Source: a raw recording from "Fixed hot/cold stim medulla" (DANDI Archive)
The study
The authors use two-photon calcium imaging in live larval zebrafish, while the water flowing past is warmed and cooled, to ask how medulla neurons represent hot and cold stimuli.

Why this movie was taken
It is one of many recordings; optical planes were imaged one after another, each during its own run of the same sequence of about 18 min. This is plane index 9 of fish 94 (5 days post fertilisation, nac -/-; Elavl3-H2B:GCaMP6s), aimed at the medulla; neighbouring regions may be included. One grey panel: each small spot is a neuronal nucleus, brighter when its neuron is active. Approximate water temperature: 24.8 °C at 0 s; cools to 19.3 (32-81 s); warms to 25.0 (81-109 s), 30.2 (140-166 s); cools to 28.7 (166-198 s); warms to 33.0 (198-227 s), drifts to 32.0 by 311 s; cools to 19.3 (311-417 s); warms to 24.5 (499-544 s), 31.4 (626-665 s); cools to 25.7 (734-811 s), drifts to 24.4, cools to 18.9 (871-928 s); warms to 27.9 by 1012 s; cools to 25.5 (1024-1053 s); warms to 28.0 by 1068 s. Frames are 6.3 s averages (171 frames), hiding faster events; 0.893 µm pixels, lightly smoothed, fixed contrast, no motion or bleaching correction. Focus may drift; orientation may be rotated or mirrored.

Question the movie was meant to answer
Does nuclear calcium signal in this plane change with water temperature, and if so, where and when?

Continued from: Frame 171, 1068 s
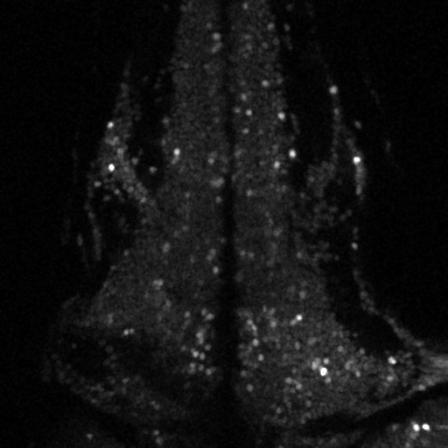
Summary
In larval zebrafish, somatosensory neurons report skin temperature to hindbrain circuits that shape swimming; H2B-GCaMP6s shows their firing as slow nuclear calcium. Here, deep cooling gave the most repeatable broad activity. Mean signal rose by about a third at 44–75, 377–420 and 871–930 s, each time as water fell below about 24 °C, and declined with warming or, in the two long cold holds, while the water stayed cold. Cooling from 31.5 to 25.7 °C (734–811 s) brought no such rise.

Heat also recruited neurons. One at each lateral edge of the medulla and an isolated cell beside a ganglion were bright in both hot periods (157–350 and 647–785 s) and dark at 25 °C and below, apart from brief flickers. Signal rose across the brain at 214–232 s. A row of edge neurons flared at 163 s, and a strand outside the brain was bright from about 220 to 257 s.

The brain also shifted repeatedly in depth, including at 559–597 s in steady water, and its depth partly followed temperature, so single-cell readings remain provisional.

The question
Yes, probably in both directions. During deep cooling, nuclear signal rose in the medulla and both halves of the wide hindbrain; three other planes of this fish and one of another fish rose at the same phases, which drift in one plane cannot explain. Decline at constant cold (427–471 and 936–967 s) argues against a purely optical effect of temperature and favours falling temperature or adaptation. During heat, a sparse medulla population, including the edge pair, switched on near 27–28 °C in both hot periods; a neighbouring plane of this fish shows many such cells on both sides. The fuller half's column and row are not secure cooling neurons: they were equally bright at 18–31 s in steady water and stayed dim during cooling at 1024–1053 s. Depth shifts still prevent counting responders or measuring their strength.

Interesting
1. The broad response may need both cold and cooling. It appeared below about 24 °C while temperature fell, not during cooling from hotter water, and decayed in the cold holds. Confidence is moderate. Cooling steps of equal size from several starting temperatures, with volumetric imaging and an activity-independent nuclear marker, would test it.

2. The medulla-edge pair could be a bilateral warm-activated circuit element. It switched on and off near 27–28 °C in both hot periods, and at the end was bright at 1030 and 1068 s (28 °C) but dim at 1043–1055 s as the water cooled toward 25.5 °C. In another plane of this fish, 58 medulla cells chosen from the first hot period divided evenly between the sides and, on average, brightened again in the second. Confidence is moderate, since depth also follows temperature and tail movement was not seen. Tail recording at locked depth would separate these.

3. The column and row recur with the same shape at 18–62, 346–420 and 785–823 s, in steady and cooling water. They may be strongly labelled or tonically active cells that mark one depth. Confidence is moderate. A ganglion neuron bright in heat and in two cold holds, but dim at 364–427 and 804–890 s, shows the same ambiguity. A second, calcium-independent nuclear label would settle both.

